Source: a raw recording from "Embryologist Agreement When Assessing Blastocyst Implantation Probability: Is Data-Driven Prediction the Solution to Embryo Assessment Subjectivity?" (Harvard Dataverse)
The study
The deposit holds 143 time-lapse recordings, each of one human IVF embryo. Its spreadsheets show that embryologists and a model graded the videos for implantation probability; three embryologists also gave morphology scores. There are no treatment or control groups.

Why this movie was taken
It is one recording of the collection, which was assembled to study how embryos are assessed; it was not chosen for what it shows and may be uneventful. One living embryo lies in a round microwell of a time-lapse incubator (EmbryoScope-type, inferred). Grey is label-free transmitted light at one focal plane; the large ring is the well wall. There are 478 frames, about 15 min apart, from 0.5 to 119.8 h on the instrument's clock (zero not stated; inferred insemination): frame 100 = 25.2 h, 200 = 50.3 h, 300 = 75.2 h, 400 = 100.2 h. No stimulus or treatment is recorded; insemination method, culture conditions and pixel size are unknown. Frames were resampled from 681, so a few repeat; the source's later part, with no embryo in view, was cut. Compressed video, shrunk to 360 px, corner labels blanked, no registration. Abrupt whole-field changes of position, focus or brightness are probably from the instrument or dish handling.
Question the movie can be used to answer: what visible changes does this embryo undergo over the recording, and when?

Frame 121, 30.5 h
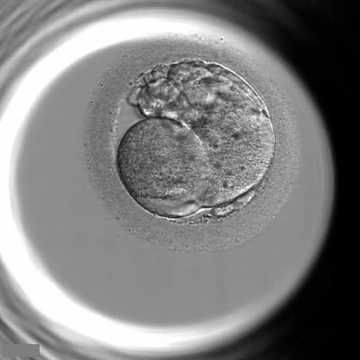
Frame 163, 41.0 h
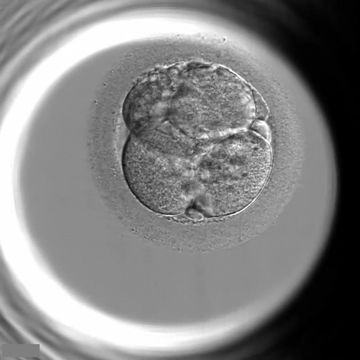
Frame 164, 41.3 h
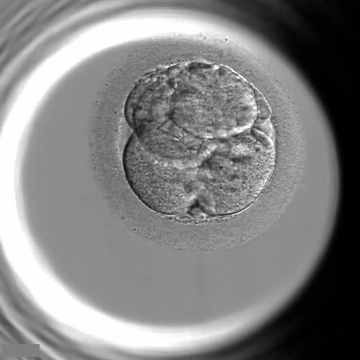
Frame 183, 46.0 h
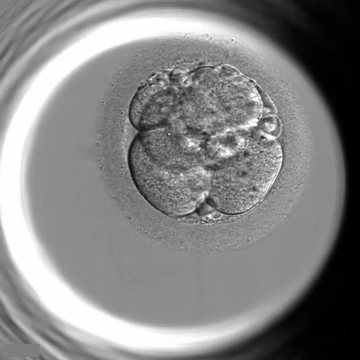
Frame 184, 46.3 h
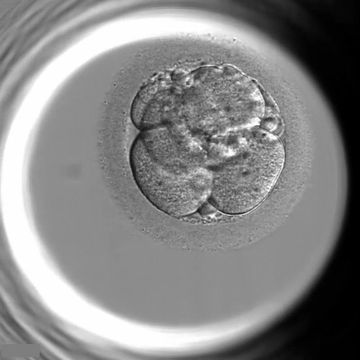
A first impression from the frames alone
The first cleavage looks equatorial relative to the polar bodies; the daughters then reorient so that the polar bodies lie in the cleft. Seen: at 24.3 h the probable polar bodies sit at one side of the zygote. At 27.8 h the visible furrow does not run through them; they lie over the outer pole of one daughter, and the furrow is also oblique to the plane between the pronuclei. By 30.5 h the boundary between the daughters has turned by a large angle (by eye), and by 34.5 to 37.8 h the polar bodies lie at the end of the cleft. Known: early cleavage is often described as meridional, passing near the polar bodies, and mouse work has debated whether polar bodies mark the cleavage plane or drift into the cleft afterwards. Inference: here the usual arrangement was produced after division, by cells turning inside the zona during the fragmentation burst. No earlier note describes this.

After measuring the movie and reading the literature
New sister cells turn, bringing polar bodies into cleft
In one human embryo of four examined, the first division did not visibly cut through the polar bodies, and over the next hours the groove between the two new cells swung by nearly 50 degrees inside a stationary shell until it met them, so a later two-cell picture alone would misreport where that embryo had divided.

This is one embryo of four examined, in one focal plane. The full sequence appears in none of the other three. Its three-dimensional orientation, the identity of the polar body in the cleft, and the cause of the movement could not be tested.

The human zygote is expected to divide first along a meridian passing near the polar bodies (PMC5081708). Mouse work holds that the furrow often forms elsewhere and that the polar body moves afterwards (PMC9337984). Here it is chiefly the cleft that moves.

At 27.75 h the egg is in two, with notches at about 125 and -28 degrees; the polar-body cluster, at 45-75 degrees, lies on the outer face of one daughter. Mostly between 28.75 and 30.75 h the lower notch travels to 77 degrees. One dark granule in the lower-right daughter goes from 29 (peak 40) to -9 degrees. The zona rotates by 0 degrees at 12 of 12 frames, and the same test recovers an imposed 30-degree turn. The cluster's near end stays at 75-78 degrees. By about 36-38 h a round body sits in the cleft.

Several measurements speak against a rigid turn. The granule at first moved the other way, its steps match the notch's poorly (r = 0.36), and the upper edge of the daughter did not follow. In YRTF_361 a granule swung 30 degrees and back with no movement of the notch. So rolling and reshaping are probably mixed.

'Equatorial' is not secured. The in-plane cluster is largely the first polar body; the second was extruded at about 88 degrees near 6 h and then left the focal plane. The division axis lies 35 degrees from that site in projection, and 18 to 90 degrees from PB2's later position, depending on unknown tilt. 'Oblique' is the safest word.

The other movies show no rule. In YRTF_361 polar bodies are swept into the furrow; in KOPC_1379 they shift to near the notch; in JEDB_1197 the boundary swings about 90 degrees within a still zona, away from the polar bodies, with few fragments. Passive re-packing is the simplest cause but is inferred.

The dataset record does not mention this; the source paper was not found openly. Monkey furrows gather polar bodies by membrane flow (PMC6814755); mouse cleavage is often non-meridional and eggs roll in the zona (PMC11741683); human studies score misalignment (PMC13221487). What is left is a measured human example in which the cleft made the main shift: a caution for reading a static two-cell image, no more.

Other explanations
(a) Zona and cells turned together: excluded, zona 0 deg with positive control. p<0.01.
(b) The 27.75 h line is only an overlap edge: overlap is present, but two outline notches and an open perivitelline gap show a real cleavage. p=0.04 as a full explanation.
(c) Polar bodies moved, cells still: cluster end stayed at 75-78 deg through f122. p=0.04 for the main shift; a small late drift (f124-150) contributes. YRTF_361 shows the opposite course (PB2 blob -67 to -99 deg in one frame, notch -86), so the method can see it.
(d) Reshaping of the daughters plus internal flow, with little true turning: the upper edge did not follow, the offset varies, and in YRTF_361 a granule swung 30 deg without the notch moving. Serious; p=0.2.
(e) Turning out of the image plane, seen in projection as a smaller or larger in-plane swing: cannot be excluded with one plane; affects the size of the angle rather than the fact of relative movement.
(f) Truly equatorial cleavage: allowed, not shown. p about 0.2.
(g) Meridional cleavage through an out-of-plane PB2: allowed by opposite tilts (70-90 deg). p about 0.2.
(h) Fragmentation drives the turn: timing fits in 1 embryo; JEDB_1197 swings with few fragments. Untested, p about 0.2 as contributor.

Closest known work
Nearest: PMC9337984 (opened; mouse): the first furrow usually forms apart from PB2, which may move near or after the completion of cleavage. Same: off-furrow polar body, relationship altered afterwards. Differs: mouse, and there PB2 moves.
PMC6814755 (opened; monkey zygote time-lapse): same - a furrow can start at right angles to the animal-vegetal axis (Fig. 3C caption) and polar bodies still end between the daughters. Differs - membrane flow carries them in DURING cytokinesis.
PMC11741683 (opened; mouse, plus re-analysis of 10 published human studies): same - first cleavage often departs from the animal-vegetal axis, PB2 can be displaced, oocytes roll inside the zona. Differs - no measured post-cleavage turn in the parts read.
PMC13221487 (opened; 241 human blastocysts, 11 focal planes): scores cleavage plane against PB2 and pronuclear axes; misaligned cases are common, with lower live-birth rates. Differs - no later turn in the passages read.
PMC5081708 and PMC5062000 (opened): canonical meridional first cleavage beginning near the polar body.
PMC11989818 (not opened; abstract only): human PB2 movement before first cleavage.
Left as new: one measured human example in which the cleft, not the polar body, made the main shift after division.

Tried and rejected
Patch NCC with rotation in the lower-right daughter: scores mostly 0.3-0.5 before f118 with scattered rotations, not used, so one granule is the only internal marker. Notch positions at frames 112-114 and 124-138 are ambiguous and carry no weight. YRTF_361 f100 gave a one-off -5 deg, 6 px zona match at NCC 0.50, taken as a registration failure because later frames return to 0; JEDB_1197 zona NCC falls to 0.43-0.47 by f120-140, though the best match stays 0 deg. Coordinates in a check for the other movies were read by eye. The claim of a rigid turn of the pair, and fragmentation as its cause, were dropped. Artefacts: frames are unaveraged, no zero-difference frames were found at f60-149, and drift is <=2 px; the single-plane projection can distort the angles but cannot by itself move the cleft relative to the zona and polar bodies.

